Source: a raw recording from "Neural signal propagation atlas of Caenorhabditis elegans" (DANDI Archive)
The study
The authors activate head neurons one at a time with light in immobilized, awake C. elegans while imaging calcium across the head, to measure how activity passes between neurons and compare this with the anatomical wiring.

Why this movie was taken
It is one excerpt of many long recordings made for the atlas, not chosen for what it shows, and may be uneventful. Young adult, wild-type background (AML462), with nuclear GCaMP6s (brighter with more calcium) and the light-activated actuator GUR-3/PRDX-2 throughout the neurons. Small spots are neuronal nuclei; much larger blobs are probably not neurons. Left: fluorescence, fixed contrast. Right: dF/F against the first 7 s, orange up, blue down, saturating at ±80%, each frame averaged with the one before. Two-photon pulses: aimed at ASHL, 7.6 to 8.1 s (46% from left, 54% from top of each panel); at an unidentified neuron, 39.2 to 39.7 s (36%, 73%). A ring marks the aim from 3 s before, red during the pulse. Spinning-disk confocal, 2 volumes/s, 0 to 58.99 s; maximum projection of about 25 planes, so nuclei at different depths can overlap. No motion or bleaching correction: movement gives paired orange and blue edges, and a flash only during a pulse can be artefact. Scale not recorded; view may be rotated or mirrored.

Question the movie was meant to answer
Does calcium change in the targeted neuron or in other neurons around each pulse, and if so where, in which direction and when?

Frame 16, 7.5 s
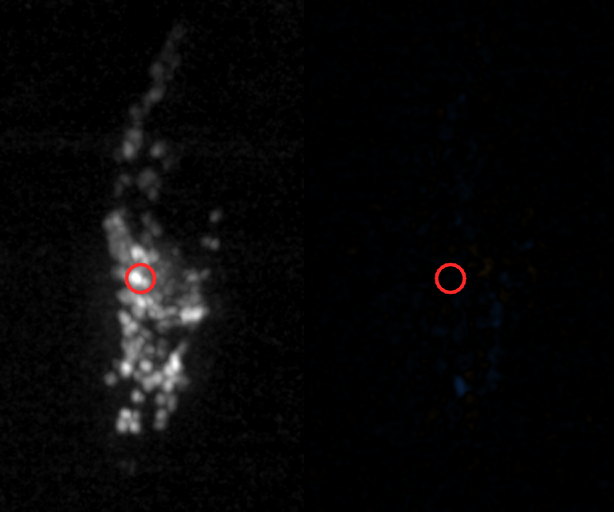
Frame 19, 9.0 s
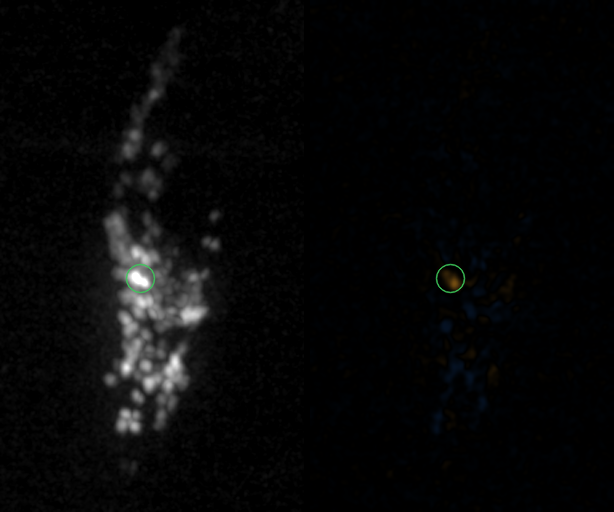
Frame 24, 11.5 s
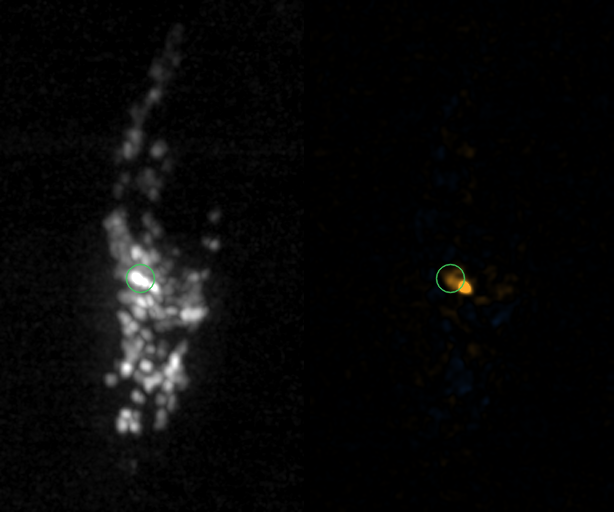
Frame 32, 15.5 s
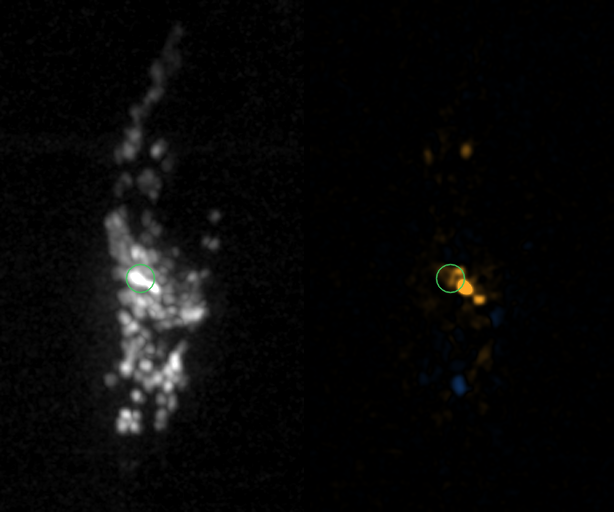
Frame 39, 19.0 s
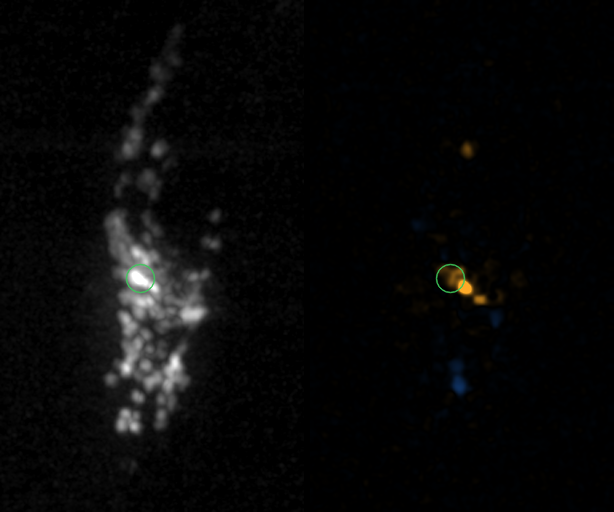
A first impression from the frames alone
ASHL's untargeted neighbour responds later but far more strongly than ASHL, then fades over a similar course. The frames show ASHL rising moderately during the pulse. The adjoining nucleus starts only at about 10 to 10.5 s, saturates the dF/F scale by 11.5 s, reaches almost three times its resting signal and is still raised at 35 s. A larger, steeper response next door could mean amplified transmission, for example into a cell with regenerative calcium entry. It could also mean this cell is the one the light really activates through slow GUR-3/PRDX-2 signalling, with ASHL's early rise being partly spill or overlap. The choice matters because the second case would give false edges between adjacent cells in a signalling map.

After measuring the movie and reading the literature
ASHL's untargeted neighbour responds later and more strongly
After one light pulse aimed at one worm sensory neuron, a nearby untargeted cell brightened about two seconds later and rose more than the cell in the ring, but this single, partly clipped recording cannot show whether it received a signal or was itself switched on slowly by the light.

What decides the cause is missing: the raw planes, the neighbour's identity, repeated or shifted pulses, and mutants could not be examined. What follows rests on one pulse in one worm.

A half-second two-photon pulse was aimed at ASHL. A nucleus inside the ring stepped up in the pulse frame and held flat. Another, outside the ring, stayed near baseline until about 9.5 s, was clearly up by 10 s, and gained at least three times its resting signal. Both faded over tens of seconds, the neighbour lasting longer. In-plane drift and background brightening were negligible. No equally strong sustained change occurred in the clip except in one further cell, close by and later. The observation is real.

The size comparison is weaker than it looks. The in-ring cell overlaps a brighter, clipped nucleus and has over three times the neighbour's resting signal, so its fractional change is understated; the neighbour's peak is clipped. In counts the neighbour still rises more, by very roughly twofold. Depth projection can create the overlap and apparent adjacency, frame averaging can blur the panel's onset by half a second, and the short excerpt gives no spontaneous event rate. None of these readily produces two onsets two seconds apart.

The cause is unsettled. Ordered recruitment, position outside the ring and no significant pulse-frame flash on the neighbour favour transmission from cell to cell. Against that, four aimed cells close to the ring centre started 1.3-6.3 s after their pulses and reached half their peak at 1.8-6.5 s. The neighbour (2.4 and 3.4 s) fits that range, while the in-ring cell's immediate step fits none of the four. The flash test is itself weak, since clear responders elsewhere also lacked a flash. I lean to transmission (about 50%) over slow direct activation (about 33%). A regenerative amplifier is untested.

The pattern was rare: 1 of 7 other measurable pulses, in 1 of 4 other movies (AWCON, worm 71), and that case has an uncertain target. The other ASHL worm did not show it by fractional change. It is not a property of ASHL shown here.

The source paper (PMC10632145), the nearest work I opened, maps downstream responses, says their amplitude varies, and reports that most close neighbours of a target do not respond. This event is one instance of that known variability. What remains is a modest caution: in this event, delay alone does not separate transmission from slow direct activation.

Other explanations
1. Direct slow GUR-3/PRDX-2 activation of the neighbour by aim offset or spill (about 33%). For: four aimed cells within 3 raw px of ring centre could be measured: M5, ASJL and two unidentified. Onsets were 1.3, 1.7, 1.5 and 6.3 s and half-rises 1.8, 2.7, 6.5 and 5.8 s; all four had at most 16% of peak at +0.5-1 s. The neighbour (2.4 s, 3.4 s, 3%) fits that range; the in-ring cell (0.4 s, 80%, partly clipped; step also on the panel) fits 0 of 4. Against: no clear flash on the neighbour; 12.6 raw px is farther than the early responders elsewhere (0.6-8.6); the in-ring cell does respond.
2. Coincidental or whole-network activity (about 12%). For: one pulse, a 59 s excerpt with a 7.6 s baseline, slow drifts elsewhere later. Against: place, timing, and no comparable event elsewhere in the clip.
3. One nucleus, depth motion, overlap or display artefact (about 5%). Against: separate peaks with different onsets, negligible in-plane drift. It does explain part of the apparent gain.

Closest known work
Nearest: PMC10632145 (opened, passages). Same data and method; reports downstream responses, variable amplitude and limited off-target activation. It differs in aggregating pairs. Left as new: only this single described event and its kinetic comparison with aimed cells.
PMC11228852 (opened, passages): TWISP strain; GUR-3-dependent rise and fall times resemble odour-evoked ones; no slow off-target neighbours in what I read.
PMC10770330 (opened, passages): ASH excites AIB and AIZ, plausible downstream cells; different stimulus, identity here unknown.
PMC6401061 (opened, passages): EGL-19-dependent all-or-none depolarisation in ASEL, a precedent for regenerative gain; no ASH pulse.
PMC5364397 (abstract only): gap junctions amplify AVA to A motor neuron transmission; a different circuit.

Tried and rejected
- Gains read from the display: not quantitative, since the left panel clips at 119 counts and the right at 80% and damps dim pixels.
- Inverting the damping: constant too variable (median 21, quartiles 9-39).
- Exponential decay constants: not comparable, panel and counts clip differently.
- Onset of 0.9 s at (153,283): set aside because it lies on the drawn ring between both cells, though it could be read against a clean 2.4 s delay.
- Locating the laser by the pulse-frame flash: usable here but weak; the ring hides pixels, a sustained step counts partly as flash, and several other pulses gave a peak away from the responder.
- Using ASHL worm 36, ASKL and AWCON as certain direct controls: withdrawn, because their responders lie 5.6-8.6 raw px from the aim and the flash did not confirm them.
- Searches for off-target confounds and reanalyses gave no direct match.

